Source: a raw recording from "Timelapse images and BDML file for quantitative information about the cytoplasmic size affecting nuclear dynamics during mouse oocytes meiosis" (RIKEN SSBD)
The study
The authors followed mouse oocytes with normal, experimentally halved or doubled cytoplasm through meiosis I by 3D confocal time-lapse, to test how cytoplasm size affects the acentrosomal spindle and chromosome alignment.

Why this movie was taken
It is one of several recordings used to track chromosomes by their kinetochores. Whether this live oocyte's cytoplasm was normal, halved or doubled is not recorded, and no genotype is given for it. Magenta: chromosomes (H2B-mCherry). Green: kinetochores (2mNeonGreen-CENP-C). The spindle is unlabelled and may be seen side-on, tilted or end-on; the 53 µm field is smaller than the cell. Each of 61 frames is a maximum projection of 29 planes 1 µm apart, so depth is lost; frames were lightly smoothed and shrunk, with fixed contrast per channel. Listed interval 3 min, 0 to 180 min from the first frame; 0.133 µm per pixel. Time of nuclear envelope breakdown is not recorded, and only part of meiosis I may be covered. Files numbered backwards (inferred) were reversed to play forward. Whole-field shifts may be microscope re-centring.

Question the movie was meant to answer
How do individual chromosomes and their kinetochores move and become arranged over time during meiosis I?

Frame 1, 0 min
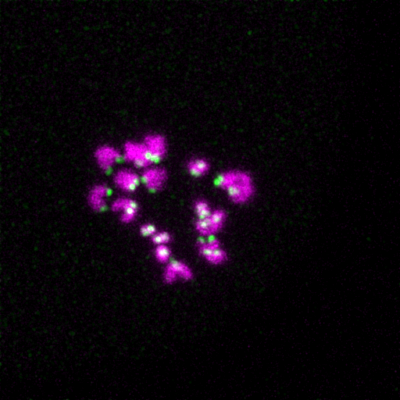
A mouse oocyte in meiosis I carries 20 bivalents, each a pair of recombined homologues held together by chiasmata and arm cohesion. Each homologue's two sister kinetochores normally act as one unit, so a correctly attached bivalent has its two CENP-C-marked kinetochore units pulled toward opposite poles. The oocyte lacks centrosomes. In other work its spindle self-organises over hours from many microtubule-organising centres, while bivalents move around the microtubule mass, congress and repeatedly correct their attachments. The study asks how cytoplasmic volume affects this; here, tracking kinetochores will show how each bivalent reaches its arrangement.

The bivalents are condensed and individualised but not aligned, which fits prometaphase. They form a loose, uneven ring roughly 20 µm across around a chromosome-free centre. Many, especially in the cluster at one side, have kinetochores on the inward face and arms pointing outward, as expected if kinetochores are engaging a central microtubule mass, though the spindle is unseen. This resembles the "prometaphase belt" described in mouse oocytes, viewed roughly end-on, but projection leaves that provisional. Many paired kinetochore signals lie only 1–2 µm apart, so strong bipolar stretching is not evident, although pairs tilted in depth would also look close. Overlap prevents a full count of 20.

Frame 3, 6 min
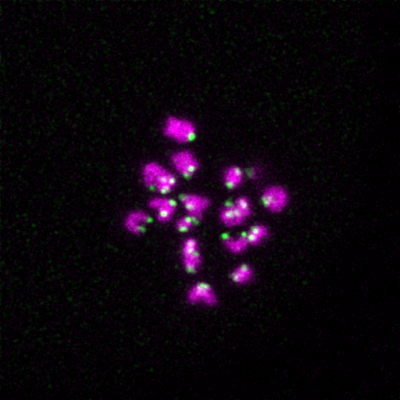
The bivalents are still in prometaphase and are moving individually as well as together. The whole group shifts about 5 µm, which could be spindle or oocyte movement or re-centring, so only changes relative to neighbours are informative. One of two adjoining bivalents at the edge moves outward by roughly 4 µm relative to the group, lining up end to end with its partner by 3 min and clear of it by 6 min. The right-hand pair also separates, and one member becomes faint, probably because it is leaving the imaged depth. The ring loosens and its empty centre narrows.

Kinetochores mostly still face inward, consistent with lateral or unstable contacts with unseen central microtubules. A C-shaped bivalent, probably the same one seen earlier beside the lower right group, now shows kinetochores about 2.6 µm apart, versus roughly 1.3 µm. That could be early bipolar pulling, but rotation into the plane would look the same. Nothing yet suggests a metaphase plate.

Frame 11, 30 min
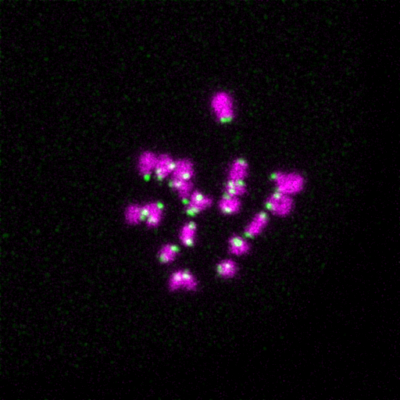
Some bivalents are probably becoming bi-oriented, while others remain poorly engaged, so this is still asynchronous prometaphase. The clearest candidate is on the right: its CENP-C signals move from about 1 µm apart to opposite ends of an elongated body, reaching 2 µm by 12 min and 3 µm by 15 min, dipping to 2 µm at 18 min, then staying roughly 3–4 µm apart from 21 min onward. Opposing kinetochore pull against the chiasmata, gained, briefly eased and regained, would produce this, though rotation into the plane may contribute. The elongated lower-left mass separates into two bivalents by 30 min, each with kinetochores near opposite ends. Several of these axes are roughly parallel and lie partly in the plane, which weakens the earlier end-on reading.

The C-shaped bivalent's kinetochores open further, to about 3.3 µm at 12 min, then close to about 2 µm by 21 min and come together by 30 min, so its apparent pull was either lost or a projection effect. The outermost bivalent drifts farther from its neighbours, with both kinetochores facing the group, suggesting that it interacts mainly with one side of the spindle. Other bivalents gather into two uneven chains, with no shared plate yet.

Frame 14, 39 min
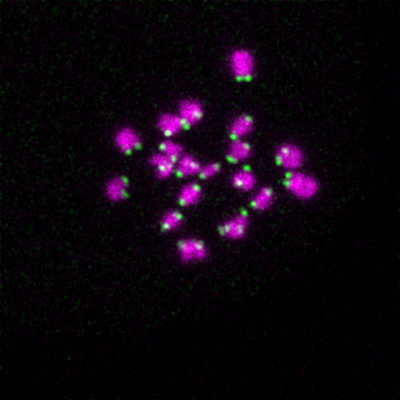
More bivalents are probably becoming bi-oriented along a shared spindle axis, while peripheral ones remain poorly engaged. By 39 min at least six inner bivalents carry CENP-C signals at opposite ends, about 2–3 µm apart, with nearly parallel axes. That agreement is hard to explain by independent tumbling and suggests a bipolar microtubule array lying at least partly in the plane.

The outer bivalents differ: two on the left move some 2–4 µm outward relative to the group, and these, the right-hand pair and the far outlier all turn their kinetochores inward, with arms outward. Arm-directed ejection by microtubules or chromokinesins could produce this, though neither is seen. The outlier no longer drifts away, holding roughly 8–9 µm from its nearest neighbour.

Two lower bivalents come together by 36 min, and one kinetochore now leads a tapering chromatin extension, a hint of pulling. The earlier elongated right-hand bivalent shortens to about 2.5 µm between kinetochores, through reduced tension or tilt. No plate has formed.

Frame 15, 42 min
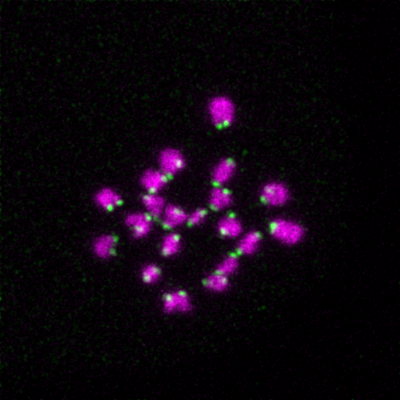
Bi-orientation is extending to the lower bivalents, with stronger stretching in some. The merged lower mass resolves into two bivalents, so the tapering extension I read as a pulled tip was mainly the end of a separate, slender bivalent; its kinetochores now sit at opposite ends, about 3 µm apart. Its end-to-end neighbour lengthens from about 2.6 to 3.4 µm between kinetochores along the same shared axis, without obvious reorientation in the plane. Opposing pull on homologues still joined by chiasmata would explain this, although tilt could contribute.

Engagement is still uneven: the lower-left bivalent's kinetochores close from about 2.1 to 1.6 µm, through lost tension or tilt. On the left, a crowded trio loosens as one member moves about 1.5–2 µm outward. The right-hand pair parts slightly further, and the outlier stays about 8 µm away, its kinetochores still inward. The roughly 7 µm shift of the whole group may be re-centring. Bivalents remain staggered along the inferred axis, without a plate.

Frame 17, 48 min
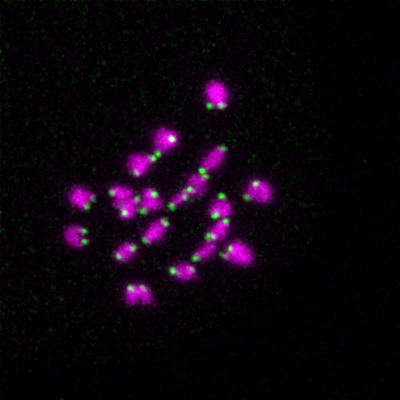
Bi-orientation is strengthening and spreading, with congression probably starting for a peripheral bivalent. An inner bivalent toward the lower left stretches from about 2.5 to 3.8 µm between kinetochores, most of it by 45 min, and its chromatin lengthens too. The upper-right chain member extends from about 3.4 to 4.0 µm. On the upper left, one bivalent's kinetochores spread from about 2 to 3 µm along the shared axis while its arms bulge outward, as expected if it bi-orients at the spindle surface.

The lower-right bivalent travels roughly 5 µm relative to the group, nearly parallel to that axis and toward its middle. Its two kinetochores still face the bi-oriented bivalents, so it is probably gliding on lateral contacts rather than being pulled from both poles. In other cells, CENP-E can drive such movement.

Two lower end-to-end bivalents now overlap, their facing kinetochores side by side. The outlier and far-left pair remain peripheral, and three bivalents line up along the axis: no plate yet.

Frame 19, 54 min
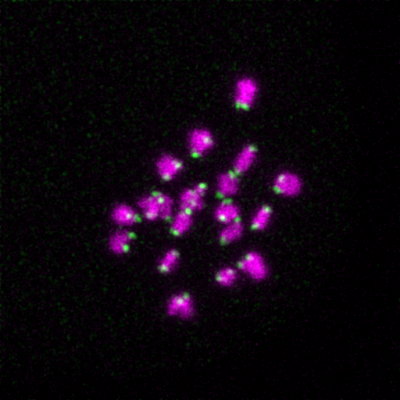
The bipolar array probably turns as a unit while bivalents slide past one another on it. Several inner bivalents tilt the same way by about 10–20°, and the peripheral bivalents turn around the group in the same sense by roughly 5°, so spindle or whole-oocyte rotation explains this better than independent tumbling.

The two overlapping lower bivalents pass through tight overlap at 51 min and separate sideways by 54 min, both still bi-oriented, with kinetochores about 3–3.5 µm apart. Their overlap hides which is which. The lower-right bivalent reverses course by 51 min, moving about 3 µm back against its neighbours with both kinetochores still facing inward. This weakens my reading of steady congression and fits changeable lateral contacts.

Stretch is not uniformly maintained: kinetochore separation falls from about 3.1 to 2.3 µm in an upper-left bivalent and 2.5 to 1.6 µm in a lower one, through lost tension or tilt. The far-left pair draws inward slightly, but no plate forms.

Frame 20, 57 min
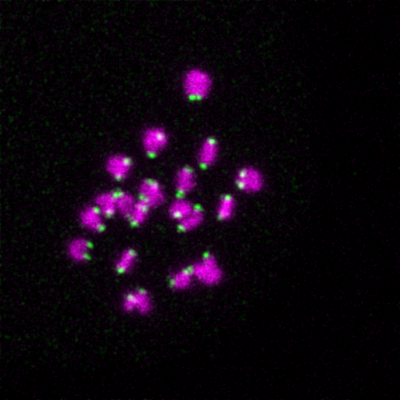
Bi-orientation is probably reaching the lower-right bivalent, whose kinetochores spread from about 1.8 to 2.8 µm as its chromatin becomes wedge-shaped, drawn out toward one of them. That suggests its earlier two-way gliding is giving way to opposing pulls, though its second kinetochore touches those of the neighbouring small bivalent, so the pairing is provisional. On the far left, the upper bivalent moves about 1.5 µm inward and its kinetochores open from 1.3 to 2.6 µm, through engagement or rotation into view, with arms still outward.

One of the two lower inner bivalents slides about 1.5 µm past its partner, still about 3.5 µm between kinetochores, bringing them more nearly level. Three right-hand bivalents tilt alike by 10–15° while the lower-left one barely turns, so rigid spindle rotation cannot be the whole explanation.

A drawn-out kinetochore tip in the left-centre cluster shortens, suggesting lost tension, though overlap obscures it. The outlier stays about 9 µm away, and no plate forms.

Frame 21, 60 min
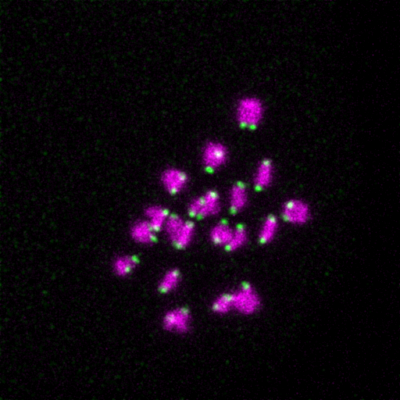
The oocyte remains in prometaphase, and its bivalents are still sliding past one another as stable bi-orientation spreads unevenly. In the upper centre, what looked like one broad bivalent resolves into two side by side, with kinetochores about 3.5 and 2.2 µm apart along similar axes. Counting both provisionally accounts for all 20 bivalents. An inner bivalent slides about 1.5 µm from the one below it, parting kinetochores that had overlapped; both remain bi-oriented.

Engagement on the far left is not held: the upper bivalent's kinetochores probably close from about 2.5 to 1.4 µm, through lost attachment or rotation, though a neighbour overlaps them. At lower right, one kinetochore is still hidden against the small bivalent, so bi-orientation remains unproven.

The group circles by about 6°, but several inner bivalent axes do not turn with it, arguing for shear along the spindle over rigid rotation. The outlier comes nearer its neighbour, 9.5 to 7.4 µm, partly because the neighbour moves outward. Its kinetochores still face inward. The shared shift of roughly 7 µm may be re-centring.

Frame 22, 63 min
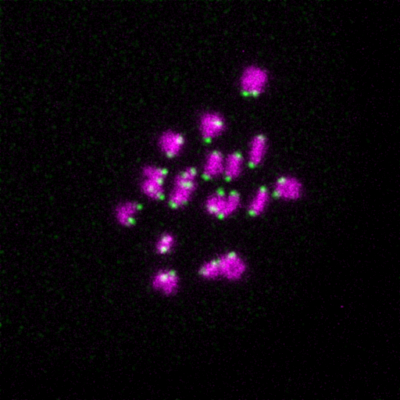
The oocyte is still in prometaphase, with stretched bivalents shuffling sideways on the spindle while others lose stretch. In the upper centre, the longer of the two abutting bivalents slides about 1.5–2 µm away from its companion and comes level with its right-hand neighbour. Its kinetochores stay about 3.4 µm apart, so it probably moves without losing bipolar pull. Its companion now overlaps the left-centre cluster, where kinetochore pairings are no longer clear.

The upper-right bivalents now have nearly parallel axes, a local step toward order. By contrast, the small lower-left bivalent closes from about 2.9 to 1.5 µm between kinetochores and its chromatin shortens, through lost tension or tilting into depth.

The peripheral bivalents circle in a common sense by roughly 5–9°, but several inner axes hardly turn, again arguing against purely rigid rotation. The outlier's gap reopens to about 8 µm, so its previous approach was not sustained congression. The lower-right bivalent's second kinetochore remains unresolved, and no plate forms.

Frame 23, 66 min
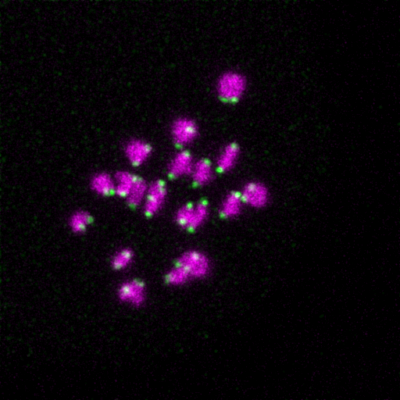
The oocyte is still in prometaphase: some bivalents gain a clearer bipolar stretch, while weakly engaged ones on the left spread outward. Beneath the lower inner group, the overlapping bivalents now show four separate CENP-C signals. The likeliest pairing gives two nearly parallel axes, about 2.5 µm long for the lower-right bivalent and 2.9 µm for its small neighbour. This strengthens the case that the lower-right bivalent is bi-orienting at the spindle surface, although alternative pairings remain possible.

The crowded left clusters open out. Their outermost member shifts about 2 µm outward relative to the group, its kinetochores only about 0.7 µm apart and facing inward, suggesting no sustained opposing pull; the lower far-left bivalent also moves out by roughly 2 µm. Arm ejection or loss of microtubule contact could explain this.

Several right-hand and upper-centre axes tilt together by about 6–13°, with slight peripheral circling in the same sense. Partial spindle rotation is therefore plausible, with local shear. The outlier stays isolated, and no plate forms.

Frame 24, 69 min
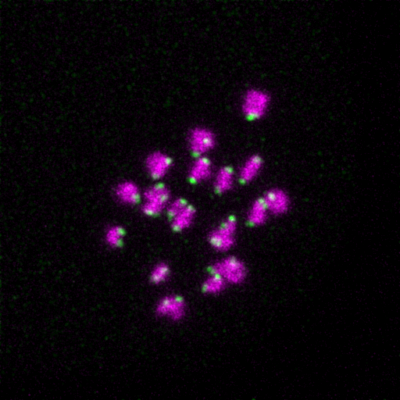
Bivalents keep sliding past one another on what is probably an internally shearing spindle, with bi-orientation held in most inner ones. The body beside the left-centre cluster, with four CENP-C signals at 66 min, now resolves into two nearly parallel bivalents, likely 3.3 and 2.4 µm between kinetochores. Some of the extreme stretch I attributed to one bivalent there may therefore have been staggered overlap. The lower inner pair does the reverse: it closes up, bringing its lower kinetochores together.

At the lower edge, the small bivalent's chromatin partly separates from its neighbour, supporting the earlier kinetochore pairing. Its span falls from about 2.9 to 2.2 µm, while the lower-right bivalent's rises from 2.5 to 3.1 µm; this second axis lies well off the shared direction, so its bi-orientation is probably immature.

The lower bivalents shift about 2 µm relative to the upper ones, but the upper axes barely turn, favouring shear over rigid rotation. The outlier remains about 9 µm away, and no plate forms.

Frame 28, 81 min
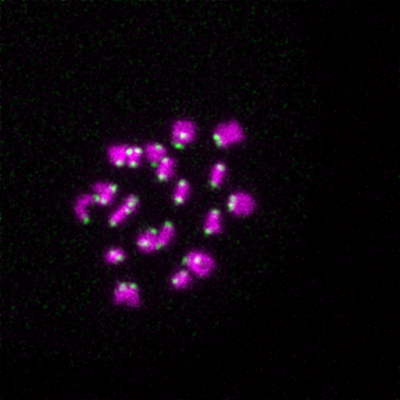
The oocyte is still in prometaphase, but peripheral bivalents on two sides are now moving in, and the outlier's isolation is ending. The outlier approaches both nearest bivalents, from about 9 to 6 µm, and now lies among the outer ring. Its kinetochores still share the inward face, so lateral gliding or one-sided pull is more likely than bi-orientation. The far-left bivalent joins the left cluster, and at 81 min its chromatin bows into an arc with CENP-C signals apparently at both ends, about 3 µm apart. Bi-orientation at the spindle surface could do this, but it shows at 81 min only, beside a neighbour whose signals may overlap.

Three right-hand inner axes swing together by roughly 30–45° until 78 min while the rim hardly turns, then mostly back, so microtubules probably splay or shear rather than rotating rigidly. The same three bivalents shorten together, from about 3.4 to 2.2–2.7 µm between kinetochores. A spindle tilting in depth, or a general drop in pull, would explain that better than three separate losses of attachment.

The lower-right bivalent does not hold its opposing pull: its kinetochores stay within 2 µm from 72 min, arms outward. The left cluster's longest body is probably two overlapping bivalents, separate at 78 min. No plate forms.

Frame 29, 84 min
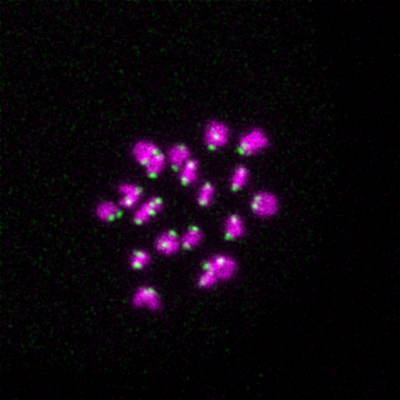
The oocyte remains in prometaphase: inner bivalents keep their bipolar arrangement while those at the rim stay weakly engaged. The far-left bivalent does not keep its arc. It rounds up within 3 min, and both kinetochores now sit together on its inward side, about 1.2 µm apart, so bi-orientation was either lost or only suggested by a neighbour's overlapping CENP-C signal.

In the upper-left pair, one bivalent slides about 1 µm along the shared axis past its partner and opens from about 1.9 to 2.7 µm between kinetochores, probably through stronger opposing pull, although tilt could contribute. The small lower-left bivalent opens from about 1.0 to 1.5 µm and turns closer to that axis, possibly re-engaging.

The lower inner pair parts sideways by about 1 µm. Four distinct CENP-C signals on the left cluster's longest body support two overlapping bivalents. The former outlier draws nearer its neighbours, about 5 µm away, its kinetochores still inward. No plate forms.

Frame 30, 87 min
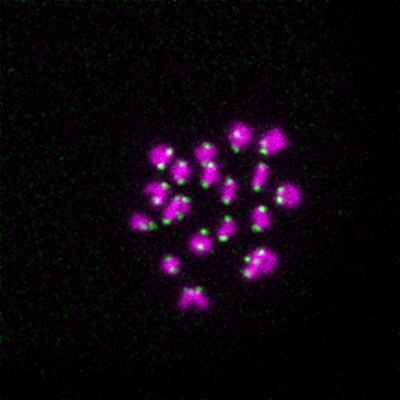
The oocyte is still in prometaphase, but its chromosomes now turn more like a single body, as expected if one bipolar spindle holds them, or if the whole oocyte rotates. The peripheral bivalents circle by about 8°, and most well-resolved inner axes tilt the same way by about 4–14°. That agreement is closer than in several earlier intervals, although a few bivalents turn more and so still move individually.

Bipolar pull is probably strengthening in the right-hand chain, where one bivalent extends from about 2.5 to 3.1 µm between kinetochores and two neighbours lengthen slightly. The upper-left pair parts by about 1.2 µm, each keeping separated kinetochores. In the left cluster, the longest body broadens into two nearly parallel bivalents, supporting the overlap reading.

The small lower-left bivalent swings back off the shared axis, so its apparent re-engagement was not stable. At opposite ends of the group, the former outlier and a V-shaped bivalent with splayed arms both keep their two kinetochores about 1 µm apart on the inward side, and no plate forms.

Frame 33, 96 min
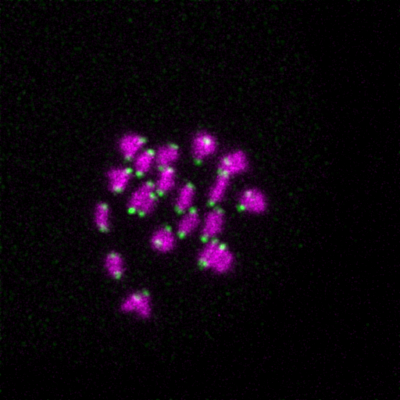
Opposing pull is probably strengthening across much of the spindle, so the oocyte seems to be moving into a more stretched, bi-oriented prometaphase. The lower right-hand chain bivalent lengthens steadily from about 2.7 to 4.3 µm between kinetochores, past its earlier 3.4 µm. Two inner bivalents go from about 2.7 to 3.6 µm, and an upper-left one from about 2.4 to 3.3 µm. Part of this recovers stretch that several shared before they shortened together around 78–84 min. Maturing end-on attachments or spindle elongation could do this, although a common tilt back into the image plane would also lengthen many at once.

The rim is joining in. The far-left bivalent's kinetochores open from about 1.2 to 2 µm by 93 min, then to about 3 µm as its chromatin narrows between them, clearer evidence of bi-orientation than its earlier arc. The small lower-left bivalent reaches about 2.7 µm by 93 min and roughly holds it, though its axis still swings.

Inner axes tilt by about 10–15° and the periphery circles the same way by roughly 4–7°, favouring partial spindle rotation. The former outlier and the V-shaped bivalent at the other end stay arms-outward with kinetochores inward, and no plate forms.

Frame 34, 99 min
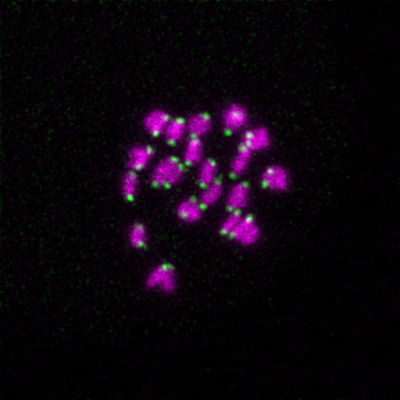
The oocyte remains in prometaphase, with bi-orientation mostly holding while bivalents slide along the spindle. In the upper-left group, one bivalent moves about 1.5 µm past its outer neighbour, so three now sit side by side with roughly parallel axes, a local gain in register. The far-left bivalent and the one above it close by about 1.7 µm, ending almost end to end; both keep separated kinetochores, so they probably move while still pulled both ways.

At lower right, the crowded body resolves into a slender bivalent beside a rounder one. The likeliest pairing puts each one's kinetochores about 3 µm apart on similar axes, with the rounder one's arms bulging outward, renewing the case for bi-orientation at the spindle surface.

The stretching trend pauses: several spans shrink by 0.2–0.4 µm, including the right-hand chain bivalent (about 4.3 to 3.9 µm), close to measurement error. The V-shaped bivalent is now the most isolated, about 14 µm from the group's centre; its inward kinetochores close from about 1.4 to 0.7 µm or less, arms splayed outward, so it shows no sign of bi-orientation. The former outlier, on the opposite rim, has come in to about 9 µm from the centre with its kinetochores still only about 1 µm apart. No plate forms.

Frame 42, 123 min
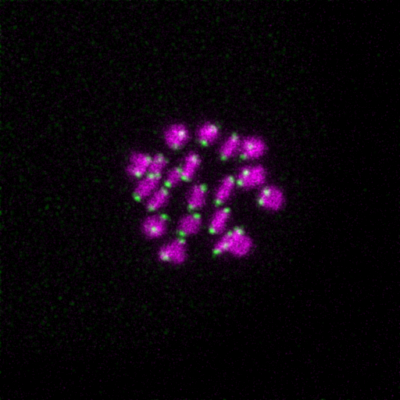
The oocyte is still in prometaphase, but its most isolated bivalents are joining the main array. The V-shaped bivalent's two kinetochores, together at 102 min, lie on different sides of its chromatin by 105 min and stay roughly 2.5–3.5 µm apart. It moves from roughly 14 to 9 µm from the group's centre, with its clearest step between 117 and 120 min. Capture by the opposite pole would explain both, making this its first credible, lasting bi-orientation, although its axis is oblique. The former outlier differs: it reaches about 7 µm from the centre by 105 min with its kinetochores never clearly parted, so it probably came in by gliding or one-sided pull.

The small lower-left bivalent joins end to end by 108–111 min, then slides alongside its neighbour by 120 min. The paired left-centre body stretches into a staggered chain as its two bivalents slide apart, confirming that it was two.

Many inner axes lean by about 20° until 114 min while the rim turns only about 3°, then swing back as the rim turns about 8° the opposite way, strongly favouring spindle shear. The group shortens from about 27 to 21 µm, and 20 bivalents are now countable. Right-hand rim bivalents, the former outlier among them, still have closely spaced, inward kinetochores, and no plate forms.

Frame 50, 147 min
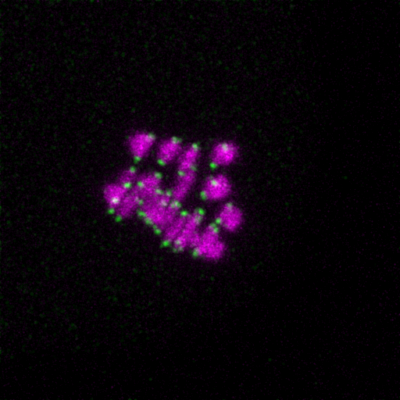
The oocyte is probably entering late prometaphase, with sliding bivalents now gathering into the first plate-like arrangement. Between 126 and 129 min the whole array turns by about 13°, inner axes and rim together with neighbours keeping their places, so the spindle or the oocyte rotates as one body here. By 132–135 min three lower-right bivalents lie side by side, and the V-shaped one moves in beside them by 138 min. By 147 min the lower and left bivalents form an oblique band about 17 µm long, roughly across the shared axis, with CENP-C signals along both edges. Bipolar pull plus congression forces from the unseen spindle would produce this.

The rim is engaging too: kinetochores of the two upper-left bivalents spread from about 2 to 3.5 µm, and those of the three right-hand ones from about 1.5 to 2–3 µm, now more nearly along that axis though still partly inward. They are probably bi-orienting at the spindle surface.

The upper row and an end-to-end inner pair stay outside the band. Either alignment is incomplete, or this is a tilted belt; spindle tilt toward side-on could also explain some of the closing-up and lengthening. Homologues have not separated.

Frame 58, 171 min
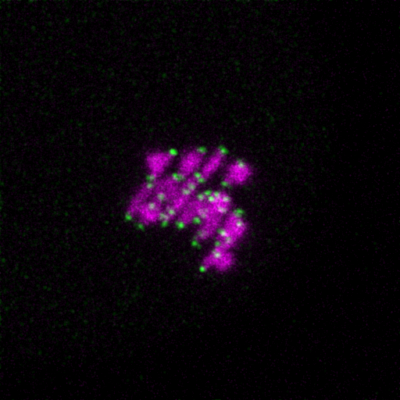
The oocyte is still in late prometaphase: its bivalents are closing up and stretching, but congression is incomplete and partly reversible. Three upper-row bivalents lengthen from about 3.4–4.1 to roughly 4.4–4.9 µm between CENP-C signals, unevenly, with clear gains after 162 min. They now lean parallel, tilted roughly 10–15° further. Stronger opposing pull on maturing attachments is likely, though tilt into the plane could contribute, and their lower kinetochores now abut those of the band.

The chromosome-poor gap beneath that row closes as the formerly end-to-end inner bivalent merges with the band and the middle right-hand bivalent moves about 2 µm inward relative to the row, about half of it by 156 min. Either bivalents are congressing, or a hollow belt is tilting toward side-on.

The rounded bivalent at the band's lower end does not stay aligned: it moves roughly 2 µm out by 159 min, returns by 162 min, and is left protruding again by 168 min as its neighbours draw toward the row. The rounded far-left bivalent also moves in, out and in again. Two offset tiers remain, without a single plate or homologue separation.

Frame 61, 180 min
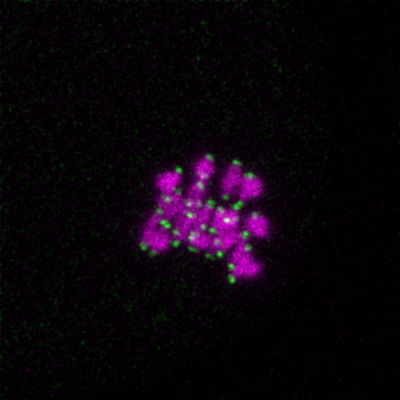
The oocyte ends the recording in late prometaphase, with most bivalents under opposing pull but still no single metaphase plate or homologue separation. The upper-row axes swing back steadily: the two right-hand ones turn by about 20–25°, while the rim turns the same way by only about 5–13°. Partial spindle rotation with internal shear fits better than rigid turning.

Pull is redistributed rather than uniformly rising. The rightmost row bivalent lengthens steadily from about 3.4 to 4.2 µm between kinetochores as its neighbour slides about 1 µm closer, whereas the second shortens from about 4.8 to 3.9 µm; tilt could contribute to both.

Congression is again reversible. One lower-right bivalent leaves the band by 180 min, its kinetochores still about 2.8 µm apart on the inward side. The lowest bivalent's probably close from 2.8 to 1.8 µm with arms outward, suggesting weakened bi-orientation, though overlap leaves pairing uncertain. My plate-like band was therefore at most a transient, partial alignment.

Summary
In mouse oocyte meiosis I, a spindle without centrosomes must pull each bivalent's homologous kinetochores toward opposite poles. This recording covers prometaphase only; spindle behaviour is inferred from H2B and CENP-C. At 0 min condensed bivalents form a loose ring about 23 µm across, many with both kinetochores facing inward. From about 12–48 min inner bivalents take up nearly parallel axes with kinetochores about 2–4 µm apart, suggesting bi-orientation on a bipolar array. Rim bivalents stay rounded, arms outward, probably on lateral or one-sided contacts; in other mouse oocytes, too, inner bivalents stretch before outer ones (PMC12457643). The group spreads to about 34 µm at 66 min, then draws together. From 48 to 99 min bivalents slide past one another, and some gain, lose and regain stretch; several shorten together around 78–84 min and lengthen again by 96 min. The early outlier moves in from about 60 to 105 min with its kinetochores still close together. A V-shaped bivalent at the opposite end probably bi-orients at about 105 min and has moved inward by 123 min. A band forms near 147 min, but bivalents leave it again. At 180 min they are compacted into about 18 µm, with some kinetochores still inward and no stable plate or homologue separation. Tilt and projection could account for some of these length changes.

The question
The movie answers this partly. It shows bivalents becoming arranged asynchronously and reversibly: kinetochores face inward (0 min), inner bivalents acquire parallel, stretched axes (48 and 66 min), stretch spreads while the group remains staggered (96 min), isolated bivalents join (81–123 min), and a partial band forms and loosens (147–180 min). Most inner bivalents therefore stretch before any shared band appears, but a rim bivalent can move in without stretching, and a tilted belt is not excluded. The movie does not show a stable metaphase plate or anaphase, so final alignment is unanswered. Projection leaves depth, some kinetochore pairings and identities through overlaps uncertain. Without a spindle label, attachment is inferred. One oocyte of unrecorded cytoplasmic size cannot show how size affects these movements.

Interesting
1. Bivalents slide 1–2 µm past neighbours while staying stretched (57–63 and 99 min). Bi-orientation may therefore not fix position, perhaps because pole-directed forces are not yet balanced. Moderately sure. Test by 3D kinetochore tracking with labelled microtubules, then with CENP-E or chromokinesin inhibited.

2. Inner axes swing by about 20–45° and mostly return while the rim turns less or even the other way (69–81, 99–123 and 171–180 min), yet from 126 to 129 min the whole array turns by 13° as one body. Microtubule bundles may splay or shear within a still-forming spindle that can also rotate whole. Fairly sure of the difference, unsure of the cause; tilt in depth may add to it. Test by imaging spindle poles and photoactivated tubulin, and by perturbing Eg5 or HSET.

3. The two most distant bivalents rejoin differently. The early outlier moves from about 16 to 7 µm from the group's centre (60–105 min) with kinetochores no more than about 1.5 µm apart. The V-shaped one keeps its kinetochores close and inward until 102 min; they part by 105 min, and it then moves from about 13 to 9 µm by 123 min. One may glide in on lateral or one-sided contacts, the other after opposite-pole capture. Fairly sure of both sequences in projection, less sure of the causes. Test with 3D microtubule imaging, cold-stable fibre assays and Aurora B/C inhibition, across cytoplasmic sizes.

